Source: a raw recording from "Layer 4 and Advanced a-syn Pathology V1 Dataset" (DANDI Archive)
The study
Alpha-synuclein preformed fibrils, which seed Lewy-like aggregates, were injected into mouse primary visual cortex (V1), and neuronal calcium was imaged there in vivo months later, to follow activity in layer 4 and, in other mice, at an advanced stage of pathology.

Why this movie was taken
It is a visual stimulation run (labelled DG, read as drifting gratings; stimulus times not stored) in live Scnn1a-Cre:GCaMP8s mouse 1845, 5 months after injection. The file does not say whether this mouse got fibrils or was a control. Two-photon imaging of GCaMP8s, targeted mainly to layer 4 excitatory neurons; it brightens when they fire and does not label aggregates. Left: fluorescence, fixed contrast. Right: same field, dF/F against each pixel's 30th percentile in this clip, 0% (black) to +60% (white), extra smoothing, dim pixels damped; fine speckle is noise, embossed edges are tissue motion. Excerpt of 59.6 s: 150 frames, 0.4 s apart, each averaging 4 raw frames (10 Hz). Frames rigidly aligned; bleaching not corrected. Scale not recorded; the picture may be rotated or mirrored.

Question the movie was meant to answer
During a visual stimulation run, which labelled cells in this V1 field change in calcium signal, if any, when, and how are the changes distributed in space and time?

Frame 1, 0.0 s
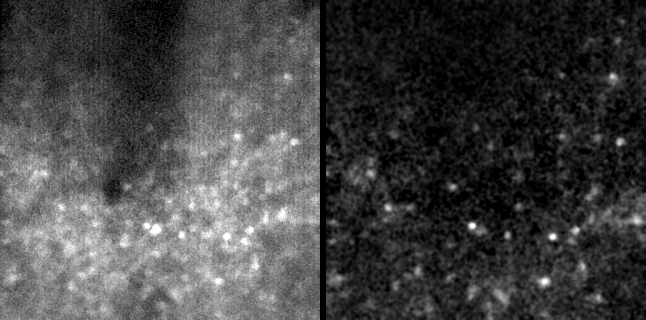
The labelled cells are mainly layer 4 excitatory neurons of V1, the chief cortical target of visual input from the thalamus. When one fires, calcium enters through voltage-gated channels and GCaMP8s brightens, then dims as calcium is cleared, so each transient is a slowed report of spiking. In mouse V1, drifting gratings typically drive subsets of cells tuned to orientation and direction, intermixed rather than grouped in columns. The run asks which cells respond and when; in the wider study, fibril-seeded alpha-synuclein aggregates might alter that activity, but this mouse's treatment is unknown and aggregates are unlabelled.

Activity is already sparse and scattered as the clip opens. A handful of compact, soma-like spots stand well above their own baselines, three or four near the top of the +60% scale, while most labelled cells stay close to theirs. Beside the most active cell of a touching pair, its larger, brighter partner is barely raised, so resting brightness, which also reflects expression and sustained calcium, does not reveal current firing. A faint diffuse rise at one edge may be neuropil. The broad dark band is probably the shadow of an overlying blood vessel, hiding cells rather than showing silent ones. Without stimulus times, this activity could be evoked or spontaneous.

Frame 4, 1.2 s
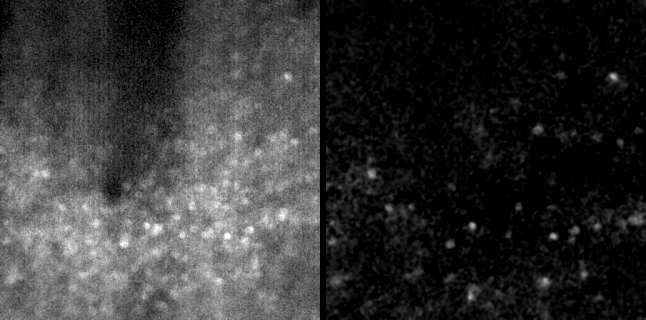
The active set of layer 4 neurons is turning over, but more slowly than the overall dimming suggests. The strongly raised cell near the edge of the field loses roughly 40% of its signal relative to its surroundings by 1.2 s, as expected when firing slows and pumps and exchangers clear calcium. In the lower cluster one cell loses about a quarter and the bright one gains slightly, so most of their apparent dimming is shared with the whole field and they may still be firing. Meanwhile, a cell above the central cluster and two below and beside the touching pair rise from about 0.8 s and stay raised, and the uppermost bright cell holds its signal throughout, so its spiking probably continues. These mixed directions argue against a pure brightness change, although a small shift in depth could also take some cells out of focus while bringing others in.

The diffuse signal between somata also drops, most sharply in the last 0.4 s. Falling shared neuropil activity could explain this, perhaps as visual drive or arousal changes, but so could a small focus shift or a change in brightness, which would exaggerate the cells' apparent decay.

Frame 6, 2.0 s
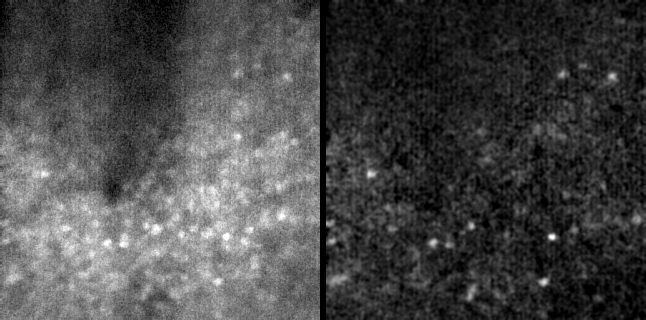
Firing keeps moving among scattered layer 4 neurons. At 1.6 s a soma below the bright one in the lower cluster steps up above its surroundings and is still raised at 2.0 s, so it has probably fired again; the bright soma itself stays strong but only follows the shared rebound. The cell above the central cluster fades, so its transient was brief. The uppermost bright cell and the one left of the vessel shadow stay raised, which fits continued spiking or slow calcium clearance.

At 2.0 s two more somata appear within one frame, one left of the touching pair and one near the uppermost cell. GCaMP8s rises quickly enough for a spike burst to do this, but the fine pattern of neighbouring somata also changes in this frame, so a small focus shift could have contributed.

The diffuse signal rebounds across the whole field, even in the vessel shadow. Local neuropil activity alone explains that poorly, which favours the brightness or focus explanation for the earlier drop too.

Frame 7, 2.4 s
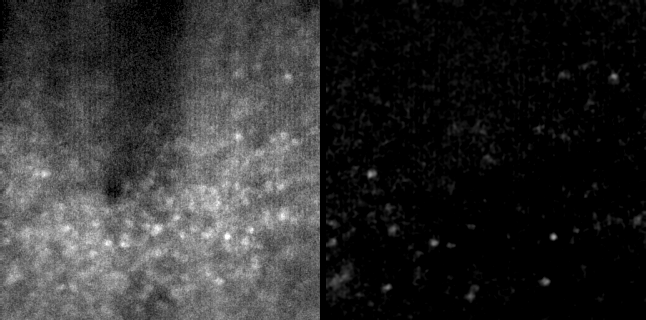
A small set of layer 4 neurons still holds raised calcium while the common signal falls again. The cell left of the vessel shadow, the bright soma in the lower cluster and the cell below it remain distinct, so they probably fired recently or are still firing. The soma left of the touching pair, which appeared last frame, also persists, favouring a real transient. Its counterpart near the uppermost bright cell has almost gone, so that rise was either brief or partly due to focus.

Two cells run against the fall: a soma between the vessel-shadow cell and the touching pair becomes clearer, and a compact spot emerges near the lower edge. Both may be starting to fire, but one frame cannot settle that.

Almost all of the diffuse signal collapses within 0.4 s, across tissue and vessel shadow alike. This second field-wide swing strengthens the focus or brightness explanation over synchronous neuropil silencing, and it makes the dimming of individual cells unreliable evidence that their spiking stopped.

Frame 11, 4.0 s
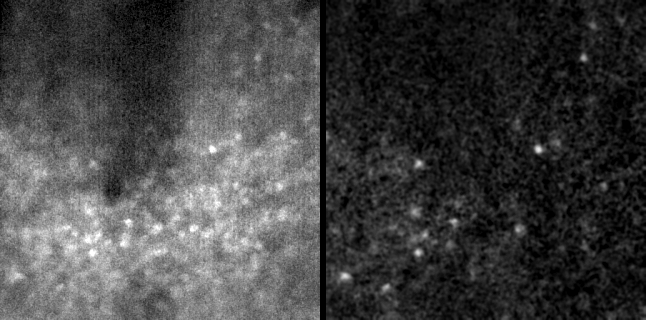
One set of layer 4 neurons falls quiet and a different set takes over. By 3.2 s, the cell left of the vessel shadow and the bright lower-cluster soma have nearly returned to baseline. This fits stopped firing and calcium clearance, although the low common signal may hide a residual tail.

At 3.2 s, two other somata begin rising, one right of the vessel shadow and one at the lower-left of the dense cell zone. Both strengthen by 3.6 s, and the first climbs further by 4.0 s. They rise before the general brightening, so these are probably real transients from renewed spiking. At 4.0 s several more somata appear, scattered around the vessel tip and out to the far upper edge, without one compact group.

This staggered recruitment could reflect a new grating or spontaneous activity. The background also rises, somewhat more around the lower-left cells, where neuropil may contribute, but its spread into the vessel shadow again implies a common brightness or focus component, so the latest, weaker onsets are less certain.

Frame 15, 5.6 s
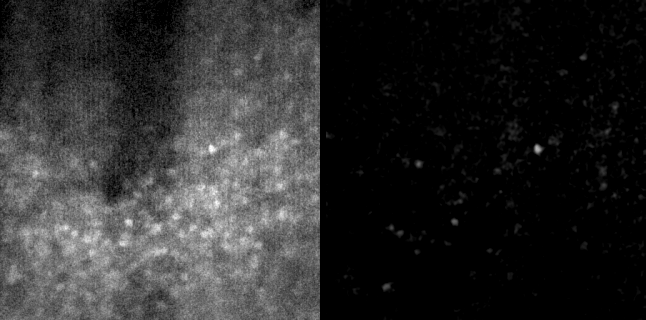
Layer 4 firing keeps passing between scattered neurons, and a cell that had been silent joins strongly. A soma just left of the vessel tip, at baseline until 3.6 s, jumps at 4.0 s and peaks at 4.4 s while the background is slightly falling, so it probably fired a burst. It lies nearer the tip than the cell left of the shadow that was active at the start, which stays weak. The new cell holds to 4.8 s, then declines. Two lower-left somata lose signal from 4.0–4.4 s, before the general collapse, as expected when spiking slows and calcium is cleared, while a third, closer to the lower edge, stays raised.

Meanwhile, two close neighbours low and left of the vessel tip rise in sequence: one by 4.4 s, the other clearest at 5.2 s. Such staggering suits separately driven cells better than one synchronous event. The cell right of the vessel shadow stays high throughout, suggesting sustained or repeated spiking.

At 5.6 s signal drops across tissue and vessel shadow together, another probable brightness or focus change. A left-edge soma, raised at 4.8–5.2 s, dims with it but still stands above its surroundings, so its apparent silencing is uncertain.

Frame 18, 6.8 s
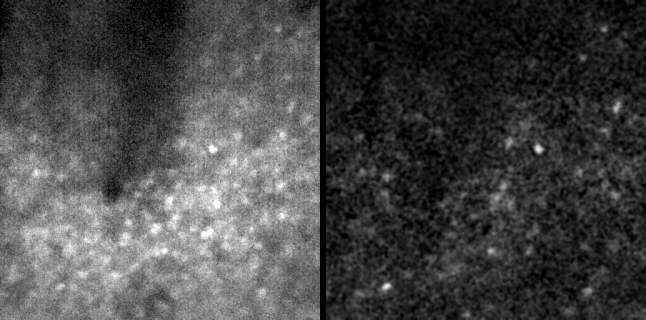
Layer 4 activity hands over again, with two earlier cells falling silent as others are recruited. The soma just left of the vessel tip and the one just below it fade by 6.0 s and are nearly lost by 6.8 s, although the common signal rises from 6.4 s. A general brightening would have lifted them, so their spiking has probably slowed and calcium is being cleared.

The cell right of the vessel shadow stays high throughout. The lower-left soma that outlasted its neighbours holds through the collapse and then gains more than its surroundings to 6.8 s, so continuing or renewed firing is likely.

From 6.4 s, somata near the far right and upper edges and one below the dense zone emerge and mostly strengthen. At 6.8 s, the central cluster and a lower-right soma join faintly. The broad rise may inflate these late changes. Shared neuropil drive could contribute, but focus or brightness remains an alternative.

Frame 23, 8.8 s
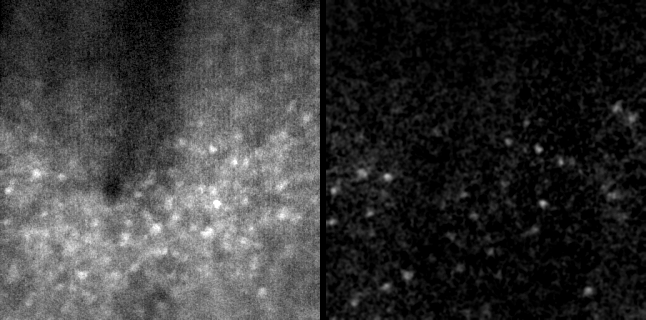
Layer 4 neurons form a staggered relay of overlapping transients. The cell right of the vessel shadow stays high until about 7.6 s, then declines stepwise, as if its long firing episode is ending and calcium is being cleared. A neighbour nearer the shadow is clearly raised by 7.2 s and holds to 8.4 s, while one on the other side builds to a peak near 8.0 s. A soma beside the central cluster emerges at 7.2–7.6 s and stays raised, as does the lower-right soma, so both probably keep spiking.

On the opposite side of the shadow recruitment is staggered too: one soma is raised from 6.8 s and climbs slowly to about 8.4 s, a cell at the field edge rises between 7.6 and 8.4 s, and another soma nearer the shadow stands out by 8.8 s. The last of these brightens as the common signal falls, so firing is likely, whether grating-driven or spontaneous. That fall makes the late dimming elsewhere less certain. The central cluster's faint rise at 6.8 s became thin streaks, so it was probably tissue motion or neuropil rather than joint recruitment.

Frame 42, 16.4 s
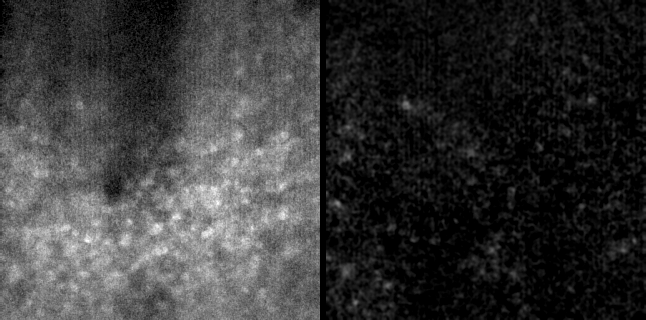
Layer 4 activity swells in two successive waves carried by different cells, then subsides. The soma left of the vessel shadow jumps at 9.2 s and stays bright at 10.0 s although the common signal has collapsed, so its firing is probably real. By 11.2 s an elongated spot below the vessel tip, either two touching cells or a soma with its proximal dendrite, exceeds the +60% ceiling, joined by a soma just above it and others toward the far side. The elongated spot starts to fade after 12 s and takes nearly 4 s, too slowly for one brief burst in GCaMP8s, so some continued spiking is likely.

At 13.6 s a second set rises almost together: a soma low and left of the vessel tip, one near the central cells and the cell far to the upper right all step up within 0.4 s. The cell right of the shadow had been re-engaging since 12.4–12.8 s and peaks with them. It and the upper-right cell were also raised at 4–5 s, so part of an earlier set returns. A changed grating, arousal or a return of focus could recruit them jointly.

By 16.4 s nearly all have faded, though the background resembles that at 15.2 s, favouring reduced firing. One soma left of the shadow newly appears, but the altered fine pattern leaves a focus shift possible.

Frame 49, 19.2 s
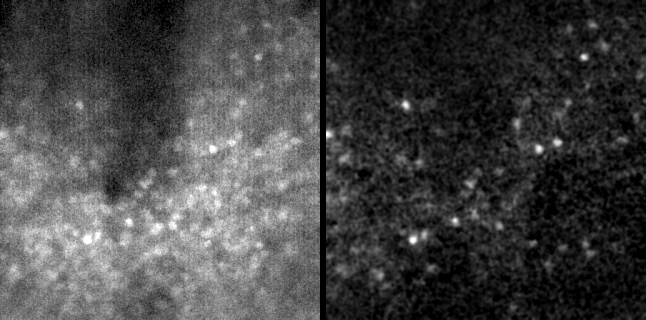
After a lull, widely separated layer 4 neurons fire nearly together. The soma left of the vessel shadow strengthens at 16.8 s, dims, then recovers by 18.8 s; its persistence favours real firing over the focus shift suspected at 16.4 s.

A soma right of the shadow begins faintly at 17.2 s. At 17.6 s it is bright, along with a touching pair low and left of the vessel tip, a soma below the tip, a left-edge cell and, more weakly, a cell far to the upper right. The background is still dark, so a general brightening cannot explain this near-synchrony. The cell right of the shadow, the one below the tip, the left-edge cell and the upper-right cell were also raised together at 4–5 s, so part of an earlier set has returned. A shared drive, perhaps a repeated grating or a change in arousal, could recruit them; a return to the same depth could add to it.

The time courses then diverge. The soma below the tip is strongest at 18.0 s and eases, the upper-right cell keeps climbing, the pair stays near the top of the scale, and a neighbour of the right-hand cell strengthens to 19.2 s. The later background rise includes the shadow, making the faintest additions uncertain.

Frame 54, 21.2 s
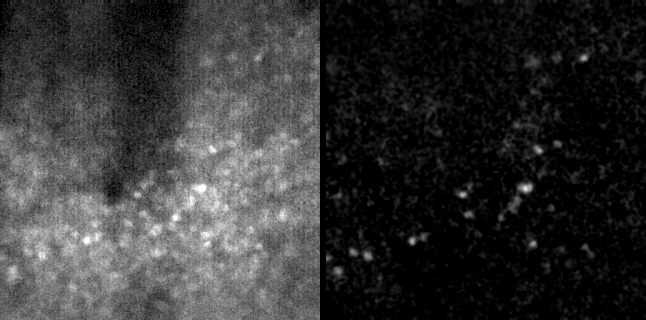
The ensemble recruited at 17–18 s winds down cell by cell while other layer 4 neurons take over. The soma below the vessel tip fades first, by 20.0 s, and the one left of the vessel shadow declines steadily but is still about half raised at 20.8 s. In the touching pair, the weaker partner catches up by 20.0 s before both dim. Cells that rose almost together therefore decay at different rates, so any shared drive was probably followed by spiking specific to each cell.

From 20.0 s, a soma in the central cells brightens, then a neighbour further from the vessel tip climbs from 20.4 s and still stands out at 21.2 s. At the lower left, one soma is raised by 20.0 s and two others strengthen by 20.8 s. Near the tip, one of two adjacent cells gains as the other fades.

The late onsets survive the field-wide collapse at 21.2 s, favouring real firing; dimming in that frame alone, including the near-loss of the cell left of the shadow, is uncertain.

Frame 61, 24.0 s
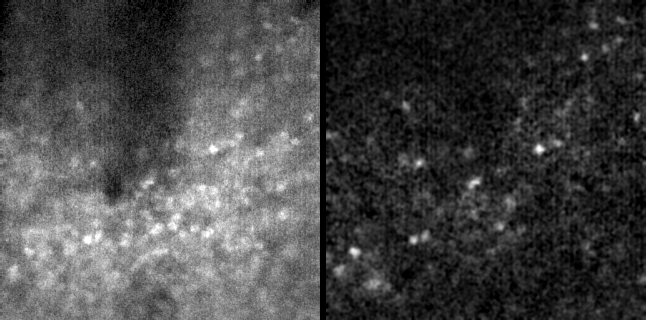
Layer 4 activity passes through an apparent lull, then a partly different set of neurons takes over. The brightest central soma outlasts its neighbours to 22.0 s, is faint at 22.4 s and has nearly returned to baseline by 23.2 s. It stays low as the common signal recovers, so its firing has probably slowed and calcium is being cleared. The field-wide dip itself includes the vessel shadow, so it cannot be read as network silence.

By 23.2 s, with the background still dark, a soma right of the shadow re-engages, a neighbour of the fading cell beside the vessel tip rises, and one of two adjacent lower-left somata climbs while its partner does not recover. This suggests renewed, cell-specific firing, possibly under a new shared drive. A broader lower-left patch also builds from 22.4 s, perhaps neuropil or out-of-focus cells.

A soma left of the shadow becomes distinct at 24.0 s, but brightening across tissue and shadow makes that late onset, and the touching pair's recovery, less certain.

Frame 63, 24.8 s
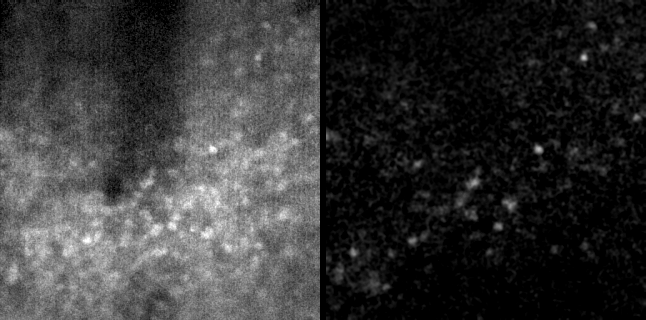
A few layer 4 neurons sustain their calcium while the rest of the 24.0 s group weakens. In the central cells, one soma and its neighbour below hold against their surroundings rather than brighten, as the common signal falls across tissue and vessel shadow. Continued firing or slow clearance could explain this, and the first cell's changing outline leaves room for focus or a second overlapping cell. The cell right of the shadow and one toward the far upper right remain distinct, which fits ongoing spiking or slow calcium clearance.

Of two cells left of the shadow, the one farther from the vessel tip has faded to a faint remnant by 24.8 s, so its rise was brief or inflated by the earlier brightening. In the touching pair, one partner is faint by 24.8 s while the other dims less, again suggesting separate time courses. The active spot beside the vessel tip stretches into a faint streak, more likely tissue motion or a nearby process than new somatic firing.

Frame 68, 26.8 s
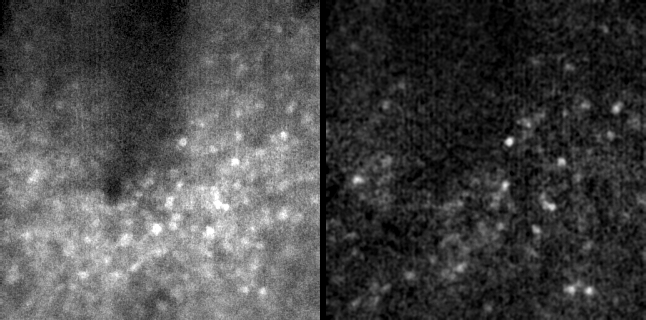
Layer 4 neurons are recruited again, first along an oblique band and then one by one, and many have been active before. The sustained cell right of the vessel shadow loses calcium by 25.6 s, so its firing has probably slowed. At that moment somata from the vessel tip through the central cells to the far right rise together, along with a lower-right cell, while the shadow stays dark. Shared visual drive or arousal could do this, but the band-like layout and diffuse haze leave room for neuropil or a small tilt in focus.

The fates then diverge. The spots beside the vessel tip drop within 0.4 s and the brightest far-right soma dims stepwise, while one central soma and the lower-right cell persist, favouring real firing. A cell at the shadow's margin appears at 26.0 s and climbs to 26.8 s, probably through continued spiking; another to its right joins at 26.4 s and holds. A left-side soma and the lower-right cell's neighbour come up last and gain more than their surroundings, so the concurrent brightening does not fully explain them.

The margin cell, the one to its right, the lower-right cell and the persisting central soma were all raised at 7–8 s. About half the cells of that earlier set are back, so an ensemble, or a depth of focus, is returning.

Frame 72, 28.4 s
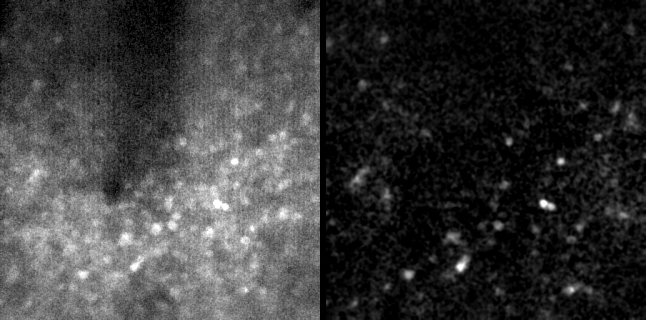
Layer 4 activity concentrates into fewer, stronger transients as the oblique-band group winds down. The elongated spot below the vessel tip, at the same place as the one that peaked at 11.2 s, builds from a weaker signal at 26.8 s to the top of the scale by 27.6–28.0 s and holds. Of two touching central somata, one is already raised at 26.8 s and the partner jumps beside it at 27.2 s; by 28.4 s the first is slightly dimmer while the partner stays at the ceiling. The elongated spot and the partner rise against a falling common signal, so renewed spiking is likely; the staggered onsets suggest shared input onto cells whose firing then differs. A soma at the lower left also strengthens gradually.

The shadow-margin cell loses calcium over more than 1 s, as expected when firing slows, while the cell to its right stays bright. In the lower-right pair, the cell that fired first at 25.6 s fades by 27.6 s, whereas its later neighbour peaks at 27.2–27.6 s and only then begins to decline. The left-side soma outlasts the background fall to 28.0 s, favouring a real response.

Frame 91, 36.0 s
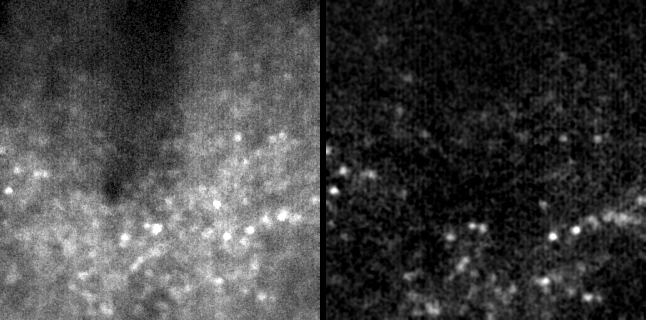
Layer 4 activity shifts to another set of neurons, and the changeover is slower than earlier ones. The central soma that outlasted its partner stays bright to 32.0 s, then fades. The cell to the right of the vessel shadow drops after 30.8 s. A soma just above the elongated spot peaks near 30.8 s, declines and rises again at 35.2 s. The elongated spot itself stays at the top of the scale to about 32 s and remains clearly raised to 36.0 s, so its firing is unusually prolonged. These separate courses fit spiking that stops independently in each cell.

The gains last longer. Left-edge somata appear by 30.8 s and remain, with differing brightness. An arc of cells brightens at the far right by 30.8–32.0 s; toward its inner end one soma climbs to 34.8 s and its neighbour follows by 36.0 s. From about 33 s the touching pair and lower-right somata that were bright at the very start return as well.

Sequential recruitment through shared drive could explain this. However, the arc's continuous haze and persistence, and the reappearance of an earlier pattern, suggest that a slow focus drift contributes. The two inner somata, compact and rising at different times, are the likelier firing cells.

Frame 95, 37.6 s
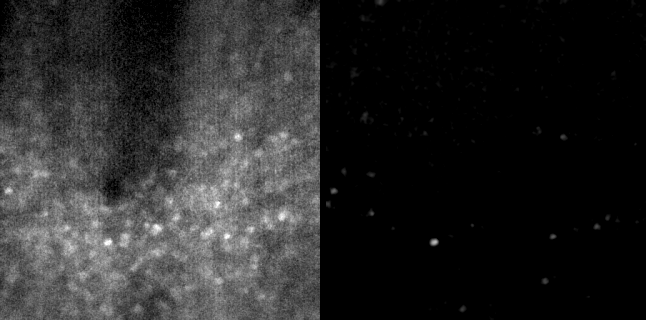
One layer 4 neuron fires strongly while the arc on the far right winds down unevenly. A soma just below the vessel tip, at baseline through 36.8 s, is raised by 37.2 s. At 37.6 s it is the brightest active cell, although signal has collapsed across tissue and vessel shadow alike. A brightness change cannot produce that, so a spike burst and calcium influx are likely.

In the arc, the second inner soma fades stepwise from 36.4 s and is nearly lost by 37.2 s, while its innermost neighbour is still clearly raised. A cell farther out becomes more distinct as the haze around it thins. These diverging courses fit separate spiking and calcium clearance. The haze's decline means that part of the arc was not a lasting change, though a returning focus shift and fading neuropil activity both remain possible. Lower-right somata and the left-edge group also weaken before the collapse; further dimming at 37.6 s cannot be read as silence.

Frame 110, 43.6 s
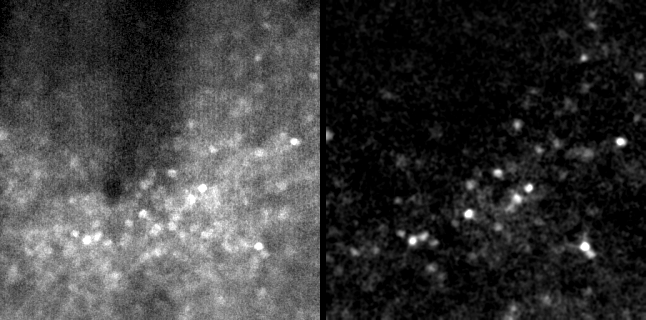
Layer 4 activity rebuilds after an apparent lull, spreading from a few strong cells to a larger scattered group that largely repeats an earlier one. Signal is low across tissue and vessel shadow at 38.4 s, so this is not evidence of network silence. The soma below the vessel tip is still detectable then, bright at 38.8–40.8 s, and clearly weaker by 41.6 s as the touching pair on its left gains calcium. A lower-right soma is strong by 39.6 s and stays so to 43.6 s, which suggests sustained or repeated spiking rather than one brief burst.

A far-right soma jumps between 40.8 and 41.6 s while the background falls, making renewed firing likely. The cell right of the vessel tip builds from 41.6 s. By 43.6 s it is bright, and two close central somata have risen sharply. The touching pair, the cell right of the shadow, the one far to the upper right and many others were raised together at about 18–21 s. Repeated visual drive or arousal could recall such a set, with unequal onsets from cell-specific firing, but a return to the same depth of focus could also show the same cells again. The surrounding haze may be neuropil.

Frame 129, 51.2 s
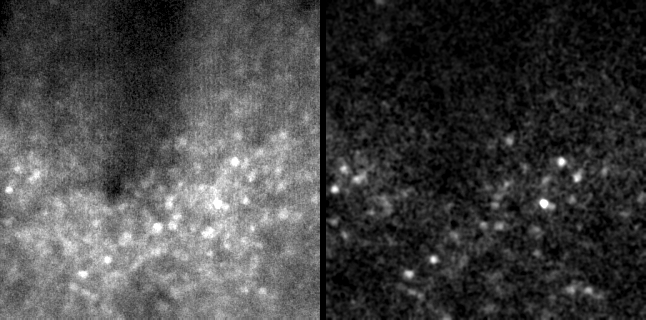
Layer 4 firing passes almost completely from one scattered set of neurons to another that has been seen before. The older set winds down unevenly: the far-right soma has lost about half its signal by 46.0 s and the lower of the two central somata weakens first, while the cell right of the vessel tip stays near the top of the scale to about 46.8 s, then declines. The lower-right soma remains clear to 47.2 s. A neighbour closer to the tip jumps at 46.0–46.4 s, holds to 47.6 s and is faint by 48.8 s, a briefer transient. A modest field-wide dip at 48.8 s exaggerates these losses, but most of these cells stay low when the background recovers, so their spiking has probably slowed and calcium has been cleared.

A different far-right soma rises from 48.4 s through that dip, favouring real firing. A central soma becomes intensely bright within 0.4 s at 49.6 s and holds to 51.2 s while an upper-right neighbour, a second lower-left soma and a left-edge group strengthen. These cells were also active around 27–32 s. A repeated grating or arousal could recruit this set again. The abrupt central onset favours firing there, although a returning focus could contribute to the slower additions.

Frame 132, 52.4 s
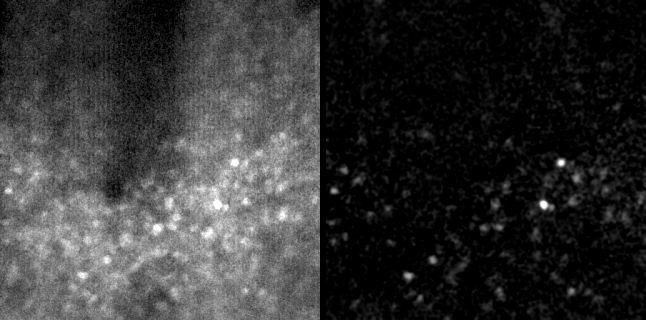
The 50 s ensemble of layer 4 neurons is narrowing to two strongly active cells. The central soma stays near the top of the scale and its upper-right neighbour barely dims, although the common signal falls stepwise across tissue and vessel shadow. Both probably keep spiking, because a general dimming would pull them down rather than hold them up.

The others lose signal gradually. The soma beside that upper-right neighbour falls to little more than half its earlier signal by 52.4 s, and the two lower-left somata dim together, the one nearer the vessel tip more. Slowing spikes and calcium clearance fit, but the falling background inflates these losses, so the cells may not be silent. In the left-edge group, the outermost cell dips, recovers at 52.0 s and dips again, more likely tissue motion than separate bursts.

A curved streak between the lower-left and central cells stands out at 51.6–52.0 s, then fades from the activity signal. It is present in the raw fluorescence throughout these frames and earlier, so it is a lasting structure, probably a labelled process or fibre-like band, that shifted or brightened slightly rather than a firing soma.

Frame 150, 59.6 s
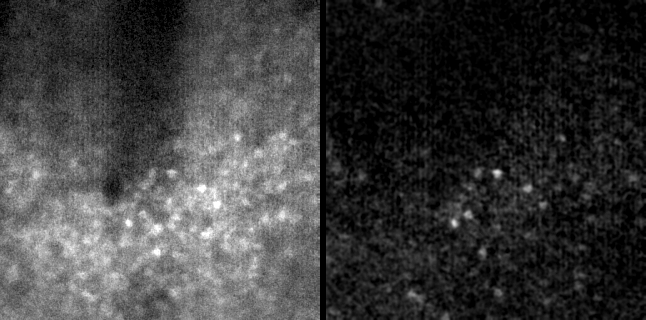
Layer 4 activity broadens, contracts, then gains two abrupt new transients. The central soma stays strong to about 58.0 s and then falls to a remnant within about 1.5 s; having been raised since 49.6 s, it probably sustained its spiking before calcium was cleared. Its upper-right neighbour is weaker by 54.8 s and nearly lost by 56.0 s, although the common signal has recovered from the collapse at 53.6 s, so its firing probably slowed sooner.

The touching pair near the vessel tip is raised from about 54.4 s and fades by 58.4 s, while left-edge and lower-left cells peak around 55.6–56.0 s. A far-right arc lasts to 58.4 s, then disappears. Much of this pattern was also present at 34–37 s, so the same ensemble or the same depth of focus has returned.

At 58.8 s two separated somata, one below and one right of the vessel tip, jump from near baseline to about +50% within 0.4 s, and both stay well above a field-wide dip at 59.2 s. Such steep, cell-limited rises strongly suggest spike bursts. By 59.6 s several weaker somata join around the tip; the loss of the arc and altered tissue detail leave a focus shift possible for those.

